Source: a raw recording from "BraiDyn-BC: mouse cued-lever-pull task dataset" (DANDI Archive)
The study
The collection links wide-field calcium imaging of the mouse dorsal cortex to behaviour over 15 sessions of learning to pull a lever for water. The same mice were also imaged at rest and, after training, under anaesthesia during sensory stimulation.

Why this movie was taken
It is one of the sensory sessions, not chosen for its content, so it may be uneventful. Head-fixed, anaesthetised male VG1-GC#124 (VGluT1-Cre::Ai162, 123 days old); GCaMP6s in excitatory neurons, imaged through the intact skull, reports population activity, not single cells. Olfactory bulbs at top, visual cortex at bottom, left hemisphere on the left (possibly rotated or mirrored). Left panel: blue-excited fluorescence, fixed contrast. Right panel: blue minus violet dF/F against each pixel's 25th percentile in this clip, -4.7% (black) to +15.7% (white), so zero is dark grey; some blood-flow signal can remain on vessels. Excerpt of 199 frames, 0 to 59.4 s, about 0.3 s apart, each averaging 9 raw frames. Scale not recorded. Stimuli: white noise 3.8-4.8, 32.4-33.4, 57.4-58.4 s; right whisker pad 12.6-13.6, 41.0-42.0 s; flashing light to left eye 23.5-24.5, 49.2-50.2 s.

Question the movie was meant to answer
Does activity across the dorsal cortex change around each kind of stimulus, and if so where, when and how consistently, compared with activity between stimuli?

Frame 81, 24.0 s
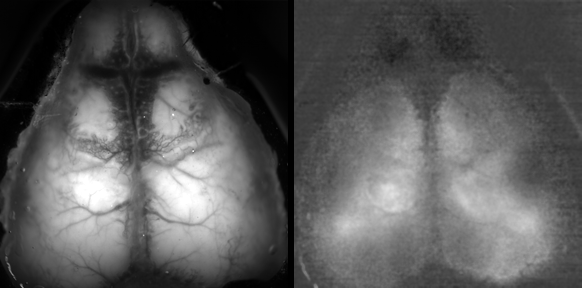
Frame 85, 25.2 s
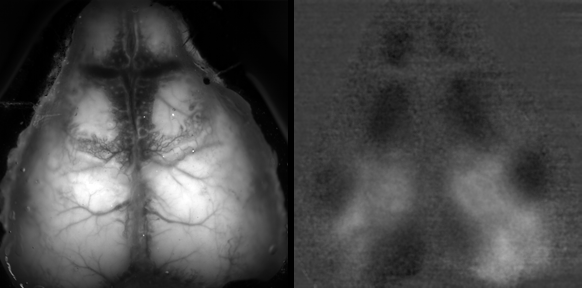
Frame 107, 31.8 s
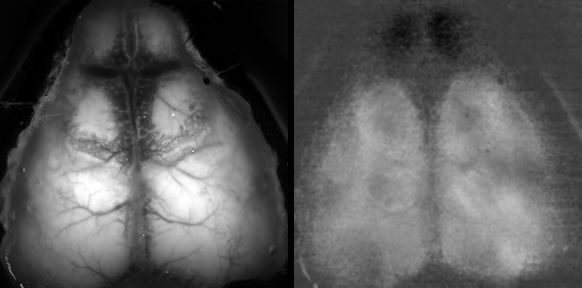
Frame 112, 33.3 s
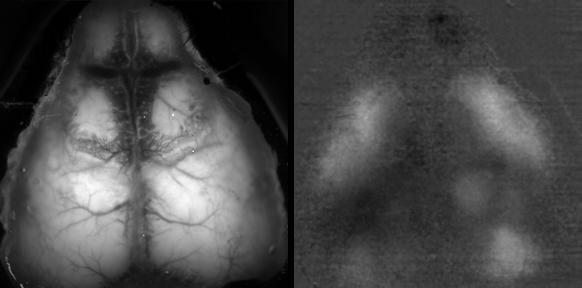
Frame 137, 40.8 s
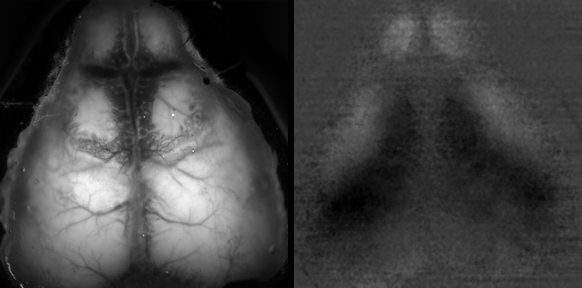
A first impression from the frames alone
Two-phase response to left-eye flashes with a larger surge about 1.6-1.7 s after the flash ends. Seen: after both flashes right lateral visual cortex overtakes the left within about a second, then peaks later at 26.1 s (to about 15%) and 51.9 s, with only a faint left counterpart. After the first flash the surge occurs while most cortex is silent and precedes the next wave. Known: left-eye input is mostly crossed, and late rebound activity in visual thalamocortical circuits has been described in other anaesthetised preparations. Inference: the late surge is probably recurrent or thalamocortical rebound, and the first one may have seeded a wave. Only two trials are present here, both on ongoing waves.

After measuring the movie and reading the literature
Flicker followed by later, larger visual-cortex surge
In one anaesthetised mouse, all four one-second flickers shown to the left eye over two days were followed by a modest rise in right visual cortex and then, 2.3 to 2.7 seconds after the flicker began, by a higher peak that was stronger on the right; none of five flickers in two other mice met the same test.

Cause cannot be tested here: there is no thalamic or spike recording, every flash lasts 1 s and only the left eye was flashed. What is seen is a reproducible late response in one mouse.

Left-eye flicker should reach right visual cortex first (established knowledge). In the main movie right visual cortex rose to 9.0 and 5.4% within a second, dipped by 2.1, then reached 15.1% at 26.1 s and 13.3% at 51.9 s, 1.6-1.7 s after the light ended. Next day both flashes again gave late peaks, 17.5 and 18.5% at +2.3 s, but with almost no dip. So 4 of 4 flashes in mouse #124 show a higher, right-biased late peak, and 2 of 4 a true trough. No sham time out of 466 met the joint size and side criterion, which was chosen after seeing the data; laterality by circular shift gave p about 0.00015. In two other mice 0 of 5 flashes met it: mouse #52 had late but bilateral peaks, mouse #130 peaked during the flash.

The delay resembles blood flow, but raw blue fluorescence shows the same surge (15.4 and 13.1%) and implied violet is nearly flat. Baseline choice, clipping and 0.3 s averaging cannot make a side-specific peak at this time, though averaging may understate a brief early response.

Several measurements limit the claim. The left rose about half as much, so it is not faint. Most late rises, measured from the trough, are near the largest spontaneous ones in the same region (8.2-12.4 against 9.5 and 8.8), so part of the height is summation; what is exceptional is the side. Timing alone has a chance of 0.026. Right visual cortex clearly led the rest on one flash only, so seeding of a wave is not established.

I favour the flash biasing the next slow-wave cycle toward right visual cortex (about 50%). With flashes excluded, this region's waves still recur every 2.1 s, close to the gap from early to late peak in three of four flashes. Offset-locked rebound (25%) and a prolonged summed response (15%) remain.

The source reports right VISp activation over the first 2 s only, which would miss the peak. Nearest is Funayama et al. (PMC4537103): late V1 activity at 0.4-2 s after brief flashes in awake mice, not evident above 200 ms. Visually seeded slow waves and a 2 s refractory period are also known (PMC9722264). What is left is a later, side-biased peak after a 1 s train under anaesthesia, in one animal. Aligning all flashes of the 25 mice would show whether it is general; varying flash length would separate onset from offset.

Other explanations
1. Offset-locked thalamocortical or recurrent rebound (about 25%). For: latency +2.3 to +2.7 s in 4 of 4 from different starting states. Untested: all flashes last 1 s, so onset and offset cannot be separated; no thalamic record. May overlap with the main account. 
2. One prolonged response, summed by slow GCaMP6s (about 15%). For: dips are 0.4 and 0.0 in 2 of 4, and the late peak rides on the early level. Against: both main flashes dip by 2.1, and all four climb 8-12 points to a peak 1.3-1.7 s after offset, which passive decay cannot make. 
3. Chance alignment of spontaneous waves (about 6% for mouse #124). For: waves come every ~2 s, late rises are mostly near the spontaneous range, timing alone has chance 0.026, and other mice fail. Against: 0 of 466 shams meet the joint criterion; p about 0.00015 for laterality. 
4. Blood-flow over-correction (under 3%). For: 2-3 s is a haemodynamic latency. Against: equal surge in raw blue. 
5. LED leak or motion (under 1%). Against: LED is off by then, stable surround, focal shape.

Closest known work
Nearest: PMC4537103 (Funayama et al. 2015, opened). Same: flash to the contralateral eye gives early (<0.3 s) and late (0.4-2 s) V1 activity; V1 reverberation or a subcortical source is proposed. Differs: awake mice for patch and LFP, 17-50 ms gratings, no evident late LFP for flashes over 200 ms, late about equal to early. Left as new here: a late, higher, right-biased peak at 2.3-2.7 s after a 1 s train under anaesthesia, in one mouse. 
PMC9722264 (opened): visually evoked calcium slow waves start in visual cortex, with a refractory period of about 2 s. Same: stimulus-seeded waves, wide-field GCaMP. Differs: isoflurane, ~0.115 s latency, no second larger wave in the passages read. 
PMC3504086 (opened): two-component V1 response to 1 s stimuli under deep isoflurane, second at ~130 ms. 
PMC10328504 (abstract only): rebound after a 120 ms off period, electrical stimulation. 
PMC12307678 (source, opened): right VISp response only.

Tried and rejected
Rejected: violet over-correction (raw blue rebuilt), LED leak, ROI choice, sham and circular-shift nulls. Could processing have made it? Baseline subtraction (each pixel's 25th percentile) cannot create timing, but makes absolute height clip-dependent, so left-right levels are compared against pre-flash or sham values where possible; display clipping touches under 2% of ROI pixels next day and 0.4% in the main movie, and would only lower peaks; 9-frame averaging (0.3 s) limits latency and may hide a fast early transient, so "larger than early" holds only for 0.3 s averages. The excerpt was not chosen for content but holds only two flashes per session of this mouse. 
Weakened by the added test: "unusually strong wave" (most late rises are near the spontaneous range) and "two-phase" (dip in 2 of 4). Wave seeding kept only as possible. In mouse #130, right-minus-left starts rising before both logged flashes, so its latencies are weak evidence. First script failed for a missing module and was rerun. Next-day flash 2 peak time moved to +2.0 s in one of nine ROI variants. One awake movie was not opened.

